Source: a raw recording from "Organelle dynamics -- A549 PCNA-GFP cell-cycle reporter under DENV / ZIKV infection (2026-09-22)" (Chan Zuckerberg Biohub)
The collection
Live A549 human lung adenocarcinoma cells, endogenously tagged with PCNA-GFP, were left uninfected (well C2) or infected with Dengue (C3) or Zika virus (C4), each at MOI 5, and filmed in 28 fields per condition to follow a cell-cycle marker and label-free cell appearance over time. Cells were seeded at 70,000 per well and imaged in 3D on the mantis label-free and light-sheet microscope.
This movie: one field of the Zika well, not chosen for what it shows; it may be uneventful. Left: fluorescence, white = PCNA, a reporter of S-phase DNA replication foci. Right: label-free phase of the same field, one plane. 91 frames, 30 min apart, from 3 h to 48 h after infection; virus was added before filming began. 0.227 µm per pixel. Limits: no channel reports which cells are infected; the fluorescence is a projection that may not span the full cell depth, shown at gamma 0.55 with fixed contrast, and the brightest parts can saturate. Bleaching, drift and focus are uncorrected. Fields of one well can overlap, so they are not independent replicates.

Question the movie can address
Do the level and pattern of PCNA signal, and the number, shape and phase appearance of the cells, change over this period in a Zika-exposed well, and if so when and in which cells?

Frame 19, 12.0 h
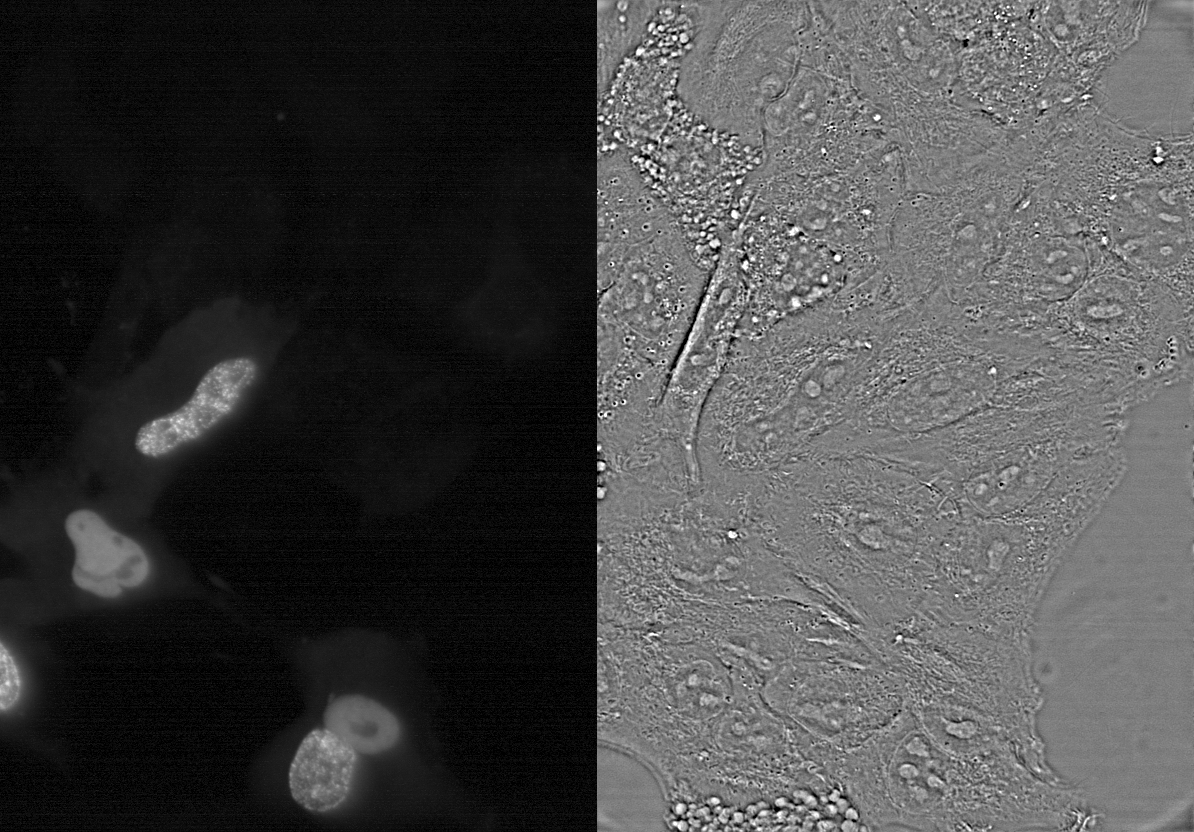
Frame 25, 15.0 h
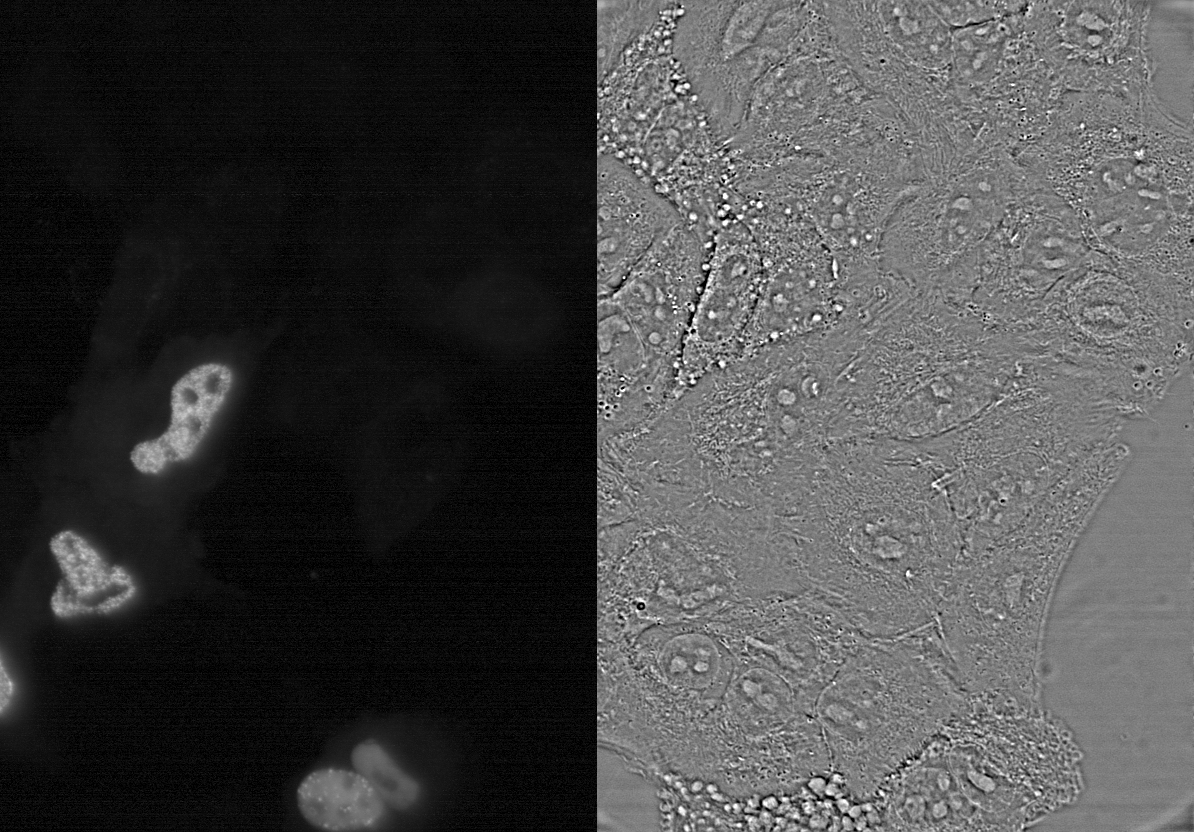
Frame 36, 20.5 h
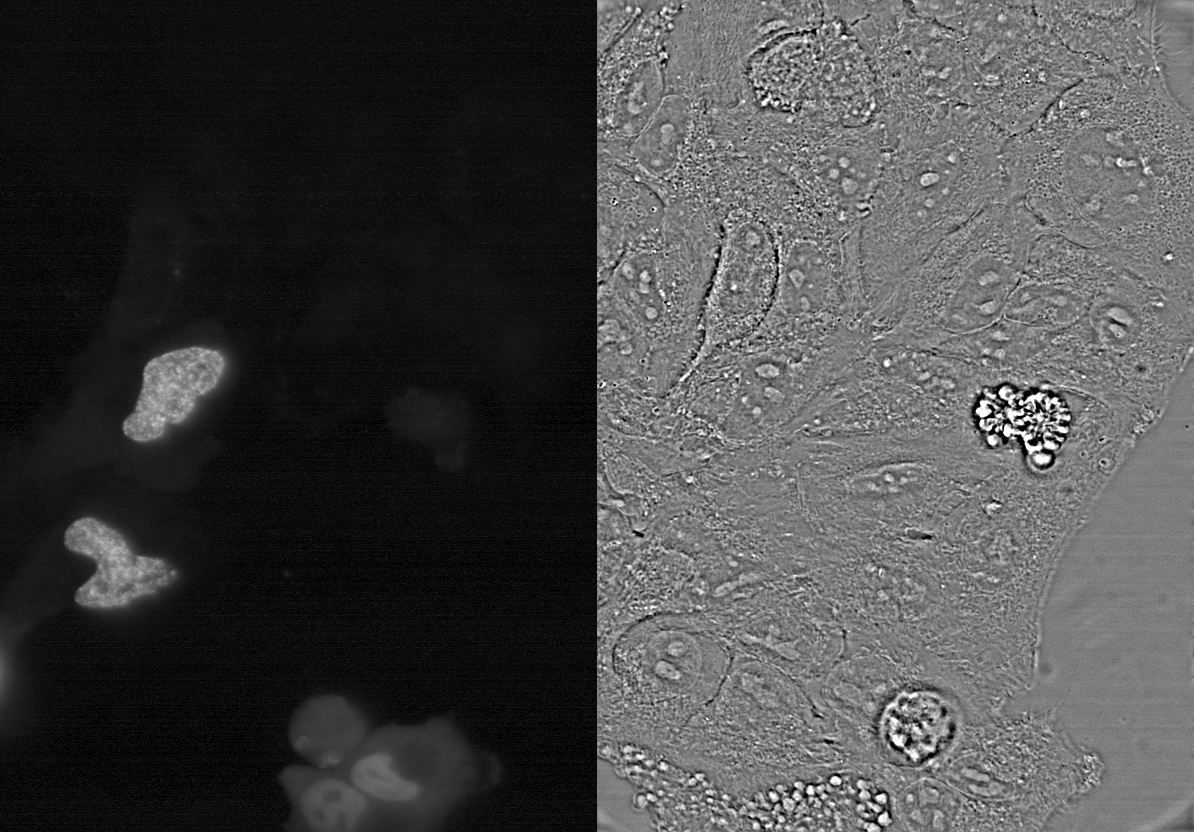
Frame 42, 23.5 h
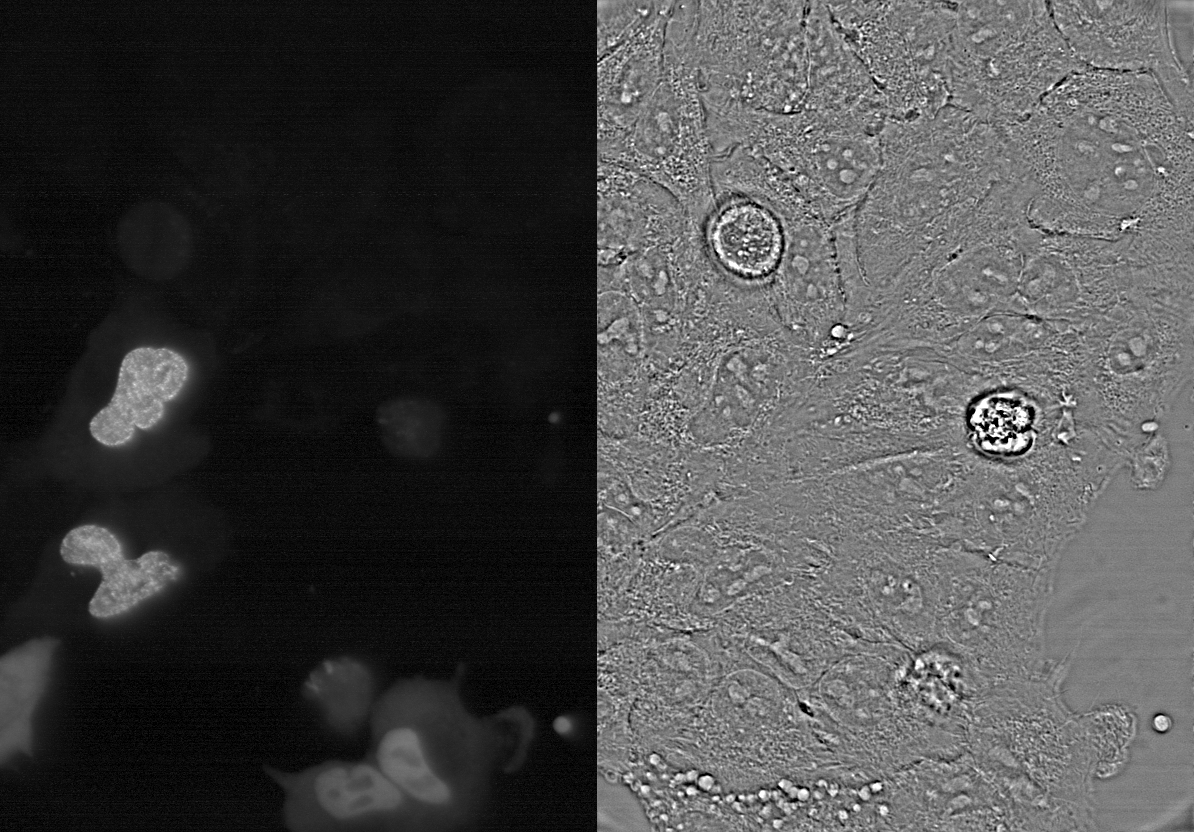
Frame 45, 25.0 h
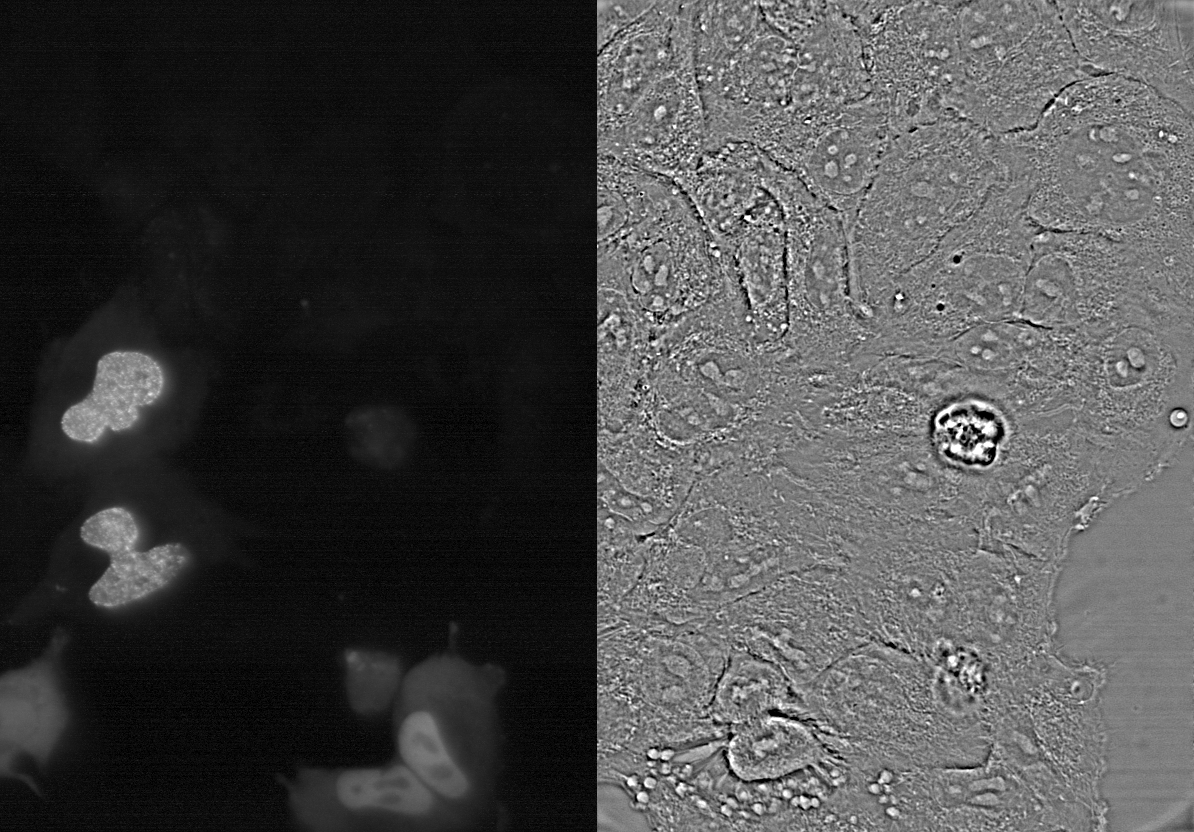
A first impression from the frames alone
Two sister S phases fade instead of reaching a late-S pattern, then both cells die. Their mother and the lowest cell each passed through coarse late-S clumps before division. These sisters, entering S at 12.0 and 13.5 h, keep a fine mesh with a lined rim, lose contrast and fragment at about 26.5 and 38 h. Both were born about 8 h after virus was added, so most of their S phase falls within the expected window of viral replication. Inference: late-origin firing or clamp retention may fail in cells cycling under infection. The two are kin, focus can blur foci, and infection is unlabelled.

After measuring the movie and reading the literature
Some Zika-well cells never finish copying DNA
In four fields of one Zika-exposed well, 6 of 10 lung cells that began copying their DNA 12 hours or more after virus never showed the final copying pattern (at least two of them simply died too early to tell), against 0 of 11 in the uninfected well; which cells were infected is unknown.

Untested first: nothing here shows which cells are infected or whether DNA synthesis stops; there is one well per condition, and the scoring was unblinded.

Cells copying DNA gather PCNA into foci that go from a fine mesh to a few coarse clumps, then spread evenly before mitosis. In this Zika-exposed field a mother cell and a lower neighbour both show the clumps. The mother's two daughters start S at 12.0 and 13.5 h with normal foci contrast (0.157, 0.173), form a rim-lined mesh, and never clump: end-peaks 0.136 and 0.103, against 0.19-0.29 in 14 uninfected S phases. Both fragment, at 26.5 and about 38 h. The first reader's "fade" holds for one at most. The first sister dies 14.5 h into S, within the 12.5-20 h that controls need. The second exceeds the longest control only slightly, and her fade comes with a blurring nuclear border.

The other movies give better evidence. Each of three further Zika fields holds such a cell. Of S phases begun at or after 12 h with known outcome, 6 of 10 in the Zika well lack late S, against 0 of 11 uninfected; without the discovery field, 4 of 8. Four late-entering Zika-well cells finish normally, and so do all five that entered earlier. Three of the other-field cells lose foci while the border stays about as sharp. Blurring the same nuclei says defocus should have dulled it in two of them; the third was not calibrated, and in two comparison nuclei the border score hardly responds to blur. Two cells lose foci long before any death; another fragments within about 2.5 h; a fourth dies inside S beside a neighbour with crisp clumps. The projection may not span the nucleus, so hidden clumps are not strictly excluded. PCNA level itself falls in two of these cells.

Inference: exposure prevents a subset of cells from completing S, about 0.55. Failed late-origin firing, stalled forks, early exit from S, falling PCNA and approaching death are not separable. Phosphorylation of eIF2alpha in Zika-infected A549 has fitting timing, and that stress response slows forks elsewhere, but Zika did not arrest translation there.

No paper comes with the record. The nearest paper opened reports Zika DNA damage with unscheduled mitosis in neural progenitors; the most relevant title could not be opened. What remains new is a small per-cell time course of incomplete S phase: a new case of a known kind, needing blinded scoring of all fields, a viral label and EdU.

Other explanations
1. Truncation by ordinary virus-associated death with S phase itself normal: about 0.5 for sister 1 and other2#22 (dead 14.5 and 13.5 h into S; controls need 12.5-20 h); about 0.25 for other2#5 and sister 2 (loss close to death); about 0.1 for other3#9 and other4#13.
2. Focus, cell lifting or incomplete projection depth: may explain sister 2's fade; about 0.15 overall. For: the projection may miss part of a nucleus, no stacks were available, and the border score is blur-insensitive in some nuclei. Against: border kept while foci fall in other2#5 and other4#13; a neighbour beside other2#22 shows crisp clumps in the same frames.
3. Bleaching or display: about 0.03. Controls show full late-S contrast at all times; at most 3 clipped pixels in any of the five measured failing nuclei.
4. Phototoxicity or well effect unrelated to virus: about 0.2; one well per condition, so not excluded.
5. Kinship: possible for the two sisters; not for other fields, unless fields overlap, which I did not exclude beyond noting that entry and loss times differ.
6. Nuclear lobing distorting the pattern: about 0.1; lobed other3#6 and other4#29 pass.
7. Falling PCNA level: about 0.15; fits other2#5 and other4#13, not other3#9.
8. Early exit from S to a G2-like state rather than stalled forks: cannot be told apart without EdU or DNA content.

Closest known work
Nearest opened: PMC9093132 (passages): Zika in neural progenitors causes DNA damage with unscheduled mitotic entry and mitotic catastrophe. Same: genome and cell-cycle disturbance under Zika. Differs: no PCNA match among the passages returned; cells enter mitosis rather than stay in S. Left as new: a per-cell time course of incomplete S phase in A549, on few cells.
- PMC10653888 (opened, passages): p-eIF2alpha in Zika-infected A549 after 12 h, peak 24 h, no Zika translation arrest; no S-phase data in passages read.
- PMC7366693 (opened, passages): integrated stress response slows forks within 1 h in U2OS; no Zika.
- PMC9606669 (opened, passages): DNA-PKcs restricts Zika in A549; no S-phase patterning in passages read.
- PMC12197577 (opened, no match for PCNA or cell cycle): review of live imaging of Flaviviridae.
- Hammack 2019 (PMC6798117): not openable, seen only as a reference; by title Zika induces a DNA damage response in neural progenitors. From memory, a lead only, it reports S-phase perturbation, so it could pre-empt the general claim.
- PMC9937006 (abstract only): coronavirus IBV, S-phase arrest through DNA polymerase delta.
- PMC5464964 (abstract only): endogenous PCNA as cell-cycle reporter.

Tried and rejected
Automatic contrast runs alone were not trusted: tracks on debris, dead bodies and split lobes (main #14, #15, #20; other3 #14; other4 #47, #61, #77) and edge or unresolved cells were excluded by looking, unblinded. Nuclear lobing was tried as an infection proxy and dropped, since lobed nuclei both pass and fail. The larger-scale contrast measure was dropped because nucleoli contaminate it. A clipped control nucleus (other6 #1, end-peak 0.159, S entry before filming) shows saturation lowers the score; not counted, though by score alone it would be a control failure. Sister 2's fade was tested for blur and could not be cleared. First Fisher tables superseded by a check. A folder other7 was present in the sandbox but not opened by me with the tool; not used.

